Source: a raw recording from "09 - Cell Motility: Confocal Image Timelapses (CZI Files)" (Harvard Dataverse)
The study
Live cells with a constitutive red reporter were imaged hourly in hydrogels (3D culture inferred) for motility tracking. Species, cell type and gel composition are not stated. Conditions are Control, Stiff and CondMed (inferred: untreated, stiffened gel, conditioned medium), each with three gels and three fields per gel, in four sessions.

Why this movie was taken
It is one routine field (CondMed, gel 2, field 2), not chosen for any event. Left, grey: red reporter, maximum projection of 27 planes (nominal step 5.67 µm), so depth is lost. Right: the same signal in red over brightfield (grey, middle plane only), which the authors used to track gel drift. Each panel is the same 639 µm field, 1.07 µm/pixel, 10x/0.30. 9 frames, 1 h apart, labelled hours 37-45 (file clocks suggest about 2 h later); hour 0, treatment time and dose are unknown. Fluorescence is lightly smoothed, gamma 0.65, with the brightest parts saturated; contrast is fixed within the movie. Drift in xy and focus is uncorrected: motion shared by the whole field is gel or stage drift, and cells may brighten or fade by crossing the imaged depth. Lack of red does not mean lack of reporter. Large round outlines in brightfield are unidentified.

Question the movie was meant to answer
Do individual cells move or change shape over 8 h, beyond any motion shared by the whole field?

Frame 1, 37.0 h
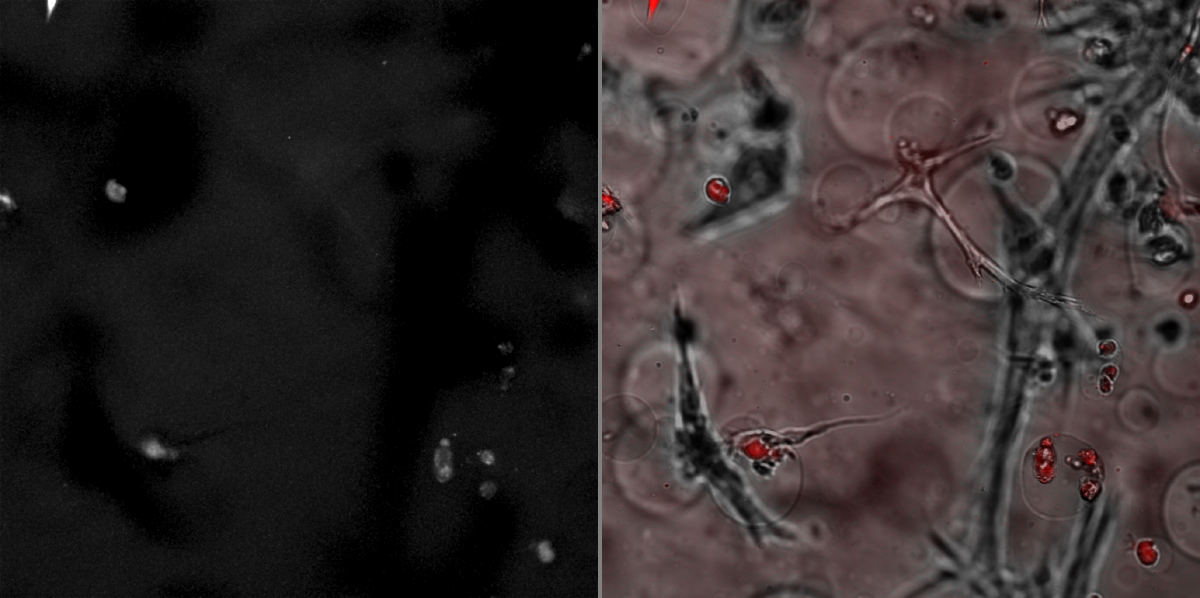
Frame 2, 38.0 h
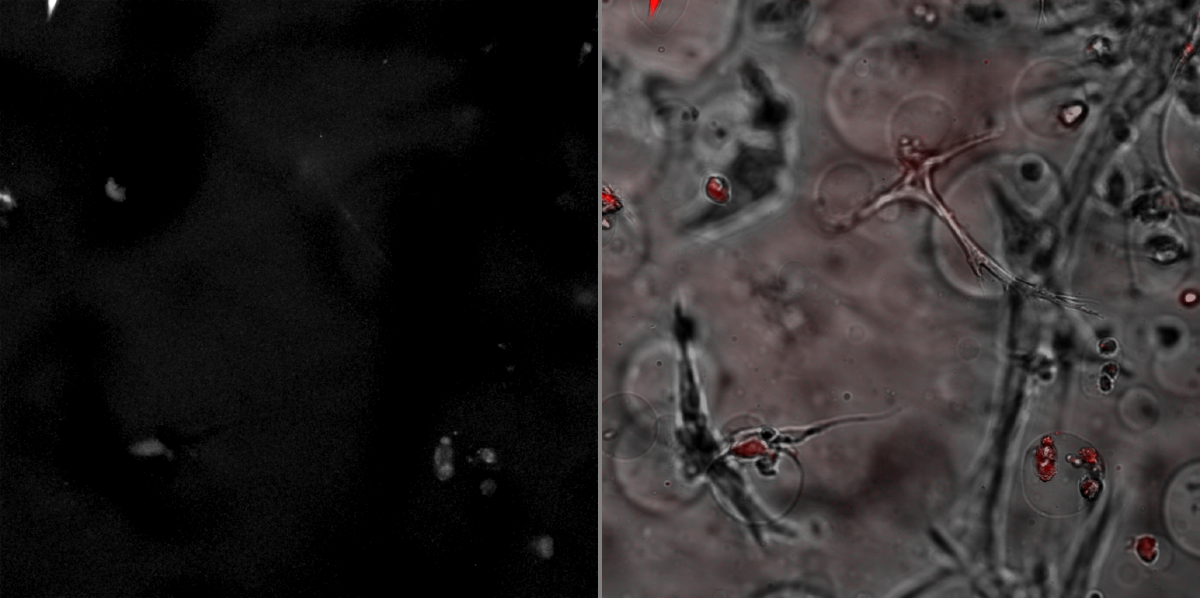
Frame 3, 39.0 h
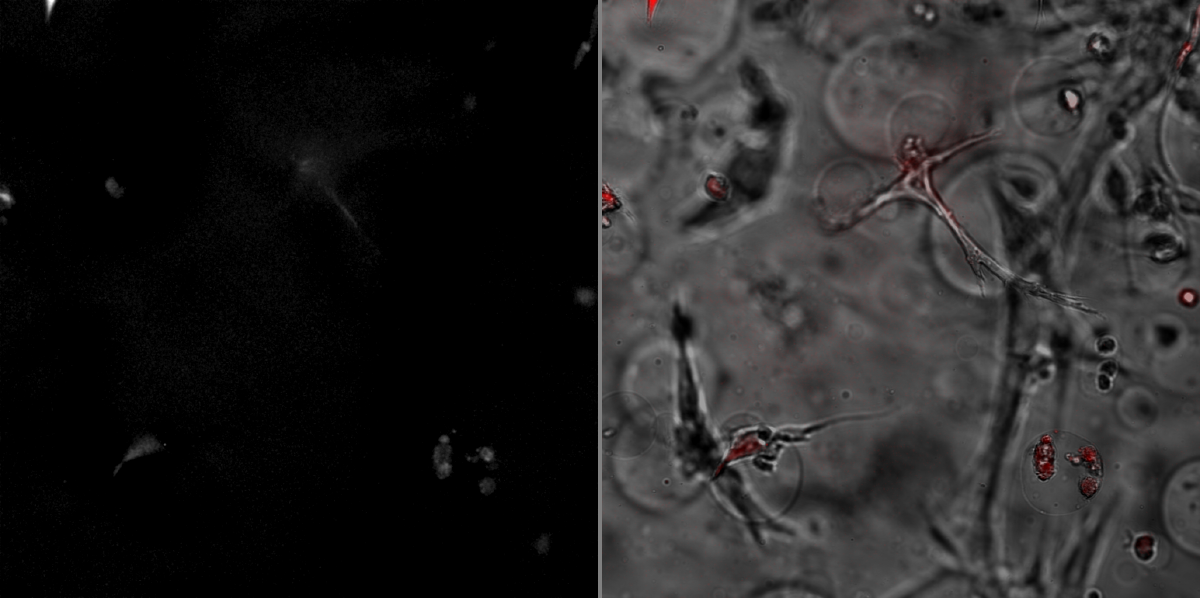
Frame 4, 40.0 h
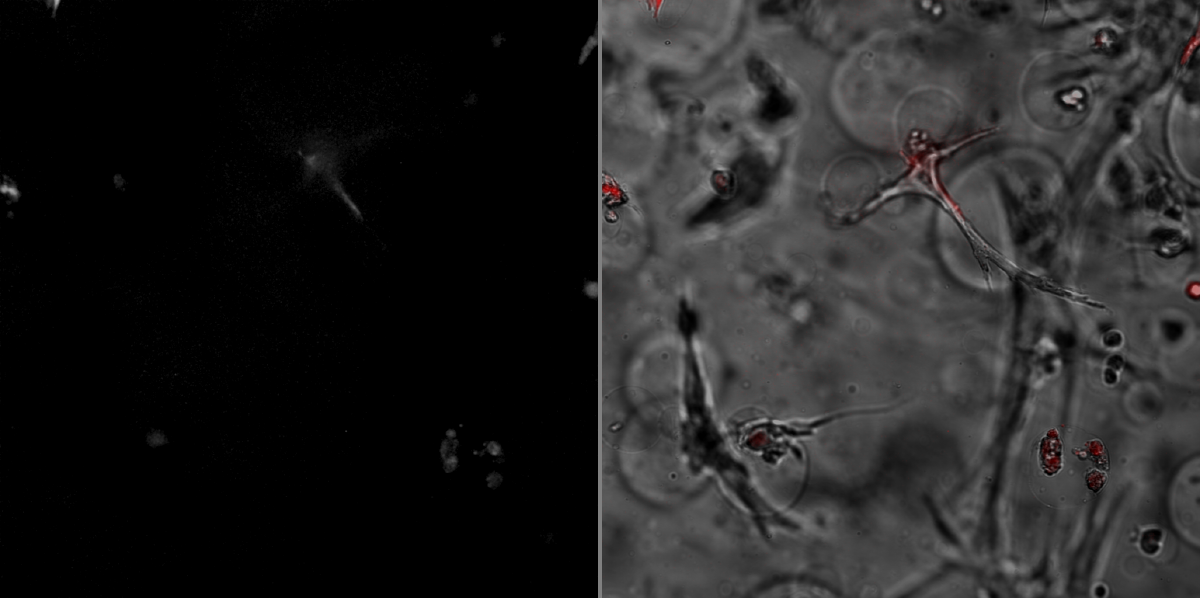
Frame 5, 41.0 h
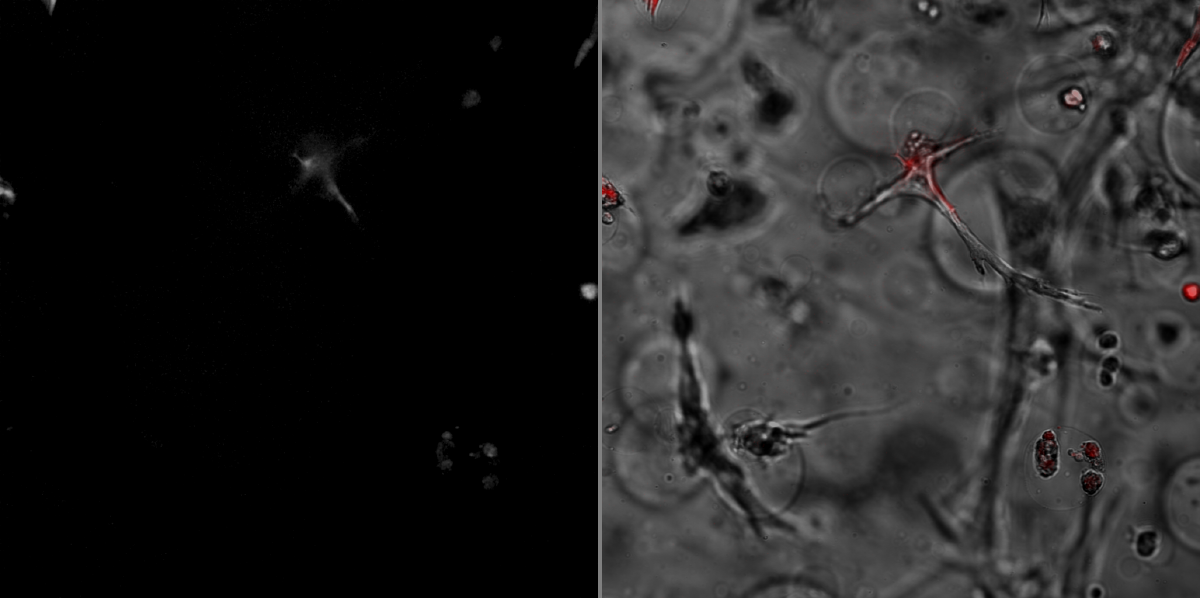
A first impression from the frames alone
Reporter rises to saturation in one cell and vanishes from others near the imaged middle plane, which a depth shift does not easily explain. Seen: the hub goes from near haze level to saturation while its brightfield outline stays sharp and its arms keep their arrangement. The round and polarized cells lose reporter by 41 h while their bodies remain visible. Inference: brightfield is the middle plane and the reporter is a maximum projection over nominally about 150 µm. A cell sharp in the middle plane should sit inside the stack throughout, so a modest depth shift should barely change its projected signal. This weakens the notes' preferred explanation. Real reporter gain in a surviving spread cell and leakage from failing cells become live alternatives, as do a wrong nominal step, a fluorescence-brightfield focus offset, or uneven excitation with depth.

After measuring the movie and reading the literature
Focus drift probably makes cells brighten and vanish
Some cells in this gel seem to gain their red label and others to lose it over eight hours, but most probably the gel is slowly moving in focus while overall brightness also dips and recovers, so the cells need not have changed at all.

Two things first. The test that would decide this, reading each cell's peak plane in the unprojected stack, could not be run. And an object-by-object focus test did not help: in gel 2, cells were sharper when reddest in only 17 of 28 cases, and the hub ran the other way. The explanation below therefore rests on comparing gels, supported by four objects judged by eye.

The red changes are real as pixel values. The hub rises about 44-fold and the round and polarized cells fall to the display floor by 41 h. They are not special: all 11 non-edge red objects in the field (about 9 independent ones) change more than two-fold, seven down and four up.

The change follows the gel. Across its three fields, 28 of 29 objects change more than two-fold between first and last frame. In a control gel and another conditioned-medium gel, 0 of 14 fall and 2 of 14 rise. Brightfield tells the same story: registered tile by tile, frame 9 resembles frame 1 at 0.40-0.47 in gel 2 but at 0.89 and 0.77 in the other two. Texture with no red in it loses fine detail too. Conditioned medium as such is not the cause in these movies. By eye, three fading objects blur as they lose red and one brightening cell comes into crisp outline. I infer that gel 2 is moving in depth. Only one gel shows this clearly, so drift and something peculiar to that gel's biology are not separated.

A separate, shared effect was missed. Background haze dips to the floor and returns in all six movies, and bright cells in stable gels dip to a median of about 0.7 and recover. This is too small to explain the hub or the lost cells.

The first reader was partly right. The hub does keep its fine detail, though its body turns from bright to dark, and a projection truly spanning 150 um should hold a cell through a modest shift. That puzzle is unresolved; a thinner or offset red depth would answer it, and the record warns that effective depth varies, but this is untested. The claim that the fading cells stay sharp is not borne out for the round and polarized cells. 

Maximum projection, black level and saturation could all create the appearance of switching on and off. I put gel motion in depth at about 80% for the field and 70% for the hub, and a true reporter change at about 10%. Focus drift is well known (PMC5943362); no source paper was found. Nothing biological is left as new. Until the stacks are read, gain or loss of red in these gel 2 projections should not be scored as expression, death or departure.

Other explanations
True reporter gain in the hub and/or leakage from failing cells as the main cause: about 8% for the field; for the hub alone about 10% (hence the novel-case figure). For: size of change, hub detail preserved, no z data. Against: 28 of 29 gel 2 objects change in three fields, 0 of 14 fall in two stable gels, one of them also CondMed.
Gel-2-specific biology (e.g. widespread stress or death in that gel): about 6%. For: only one gel clearly shows the effect, so gel and drift are confounded. Against: red-free texture changes too, and 4 of 11, 2 of 9 and 2 of 9 objects brighten.
Cell migration or gel remodelling in z: about 4%. For: the polarized cell visibly changes shape. Against: debris changes as well.
Laser, detector or medium change alone: about 2%. Median gain estimated from stable cells is 0.68-1.09 (individual range 0.49-1.45); dividing it out leaves the hub 2.4 to 96 and the round cell 42 to 0.
Bleaching alone: under 1%; it cannot brighten cells.
Wrong step, colour/brightfield focus offset or depth-uneven excitation are possible parts of the leading explanation, untested.

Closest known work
Nearest opened: PMC5943362 (passages read). Same: thermal and other focal drift in long time-lapse; 40 um of drift compensated; brightfield appearance carries z information. Differs: yeast in microfluidics, no red projection. What is left as new is only a note on one gel of this dataset, not a biological finding.
PMC9980292 (find passages only): lung fibroblasts in a synthetic hydrogel; nothing on drift returned; link to this dataset not established.
PMC5472168 BaSiC (abstract only): corrects background varying in time; not gel drift.
PMC11355451 (abstract only): lateral drift when the stage relocates; not focus.

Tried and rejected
Against the drift reading: red-maximum frames were sharper in only 17 of 28 changing gel 2 objects, about what chance would give; faders in Gel2 Image1 had unchanged sharpness, ratio 1.01; the hub's sharpness fell slightly (17 to 14) or stayed flat (0.97) as red rose; debris fine detail rose (1.15, 1.42) or fell (0.78) while red fell; the signed inside/outside brightfield ratio fell in 8 of 11, 3 of 9 and 5 of 9 gel 2 objects, so no common sign; one small object in the focus-stable control dipped from 16.6 to 2.9 and recovered to 11.0, more than the shared gain explains; the Stiff field has low brightfield correlation (0.18) with only 3 dim objects.
Shared gain as sole cause: rejected. Registering tiles separately did not remove the gel 2 decorrelation, so lateral drift is not its cause. Drift in micrometres: not estimated, no calibration stack.
Could processing have produced it? Yes in part: maximum projection hides each cell's plane and cannot distinguish loss of signal from leaving the stack; the black level turns dim into absent; saturation and gamma distort the hub; only the middle brightfield plane is shown. Spliced frames are not suspected, since brightfield correlation falls smoothly.

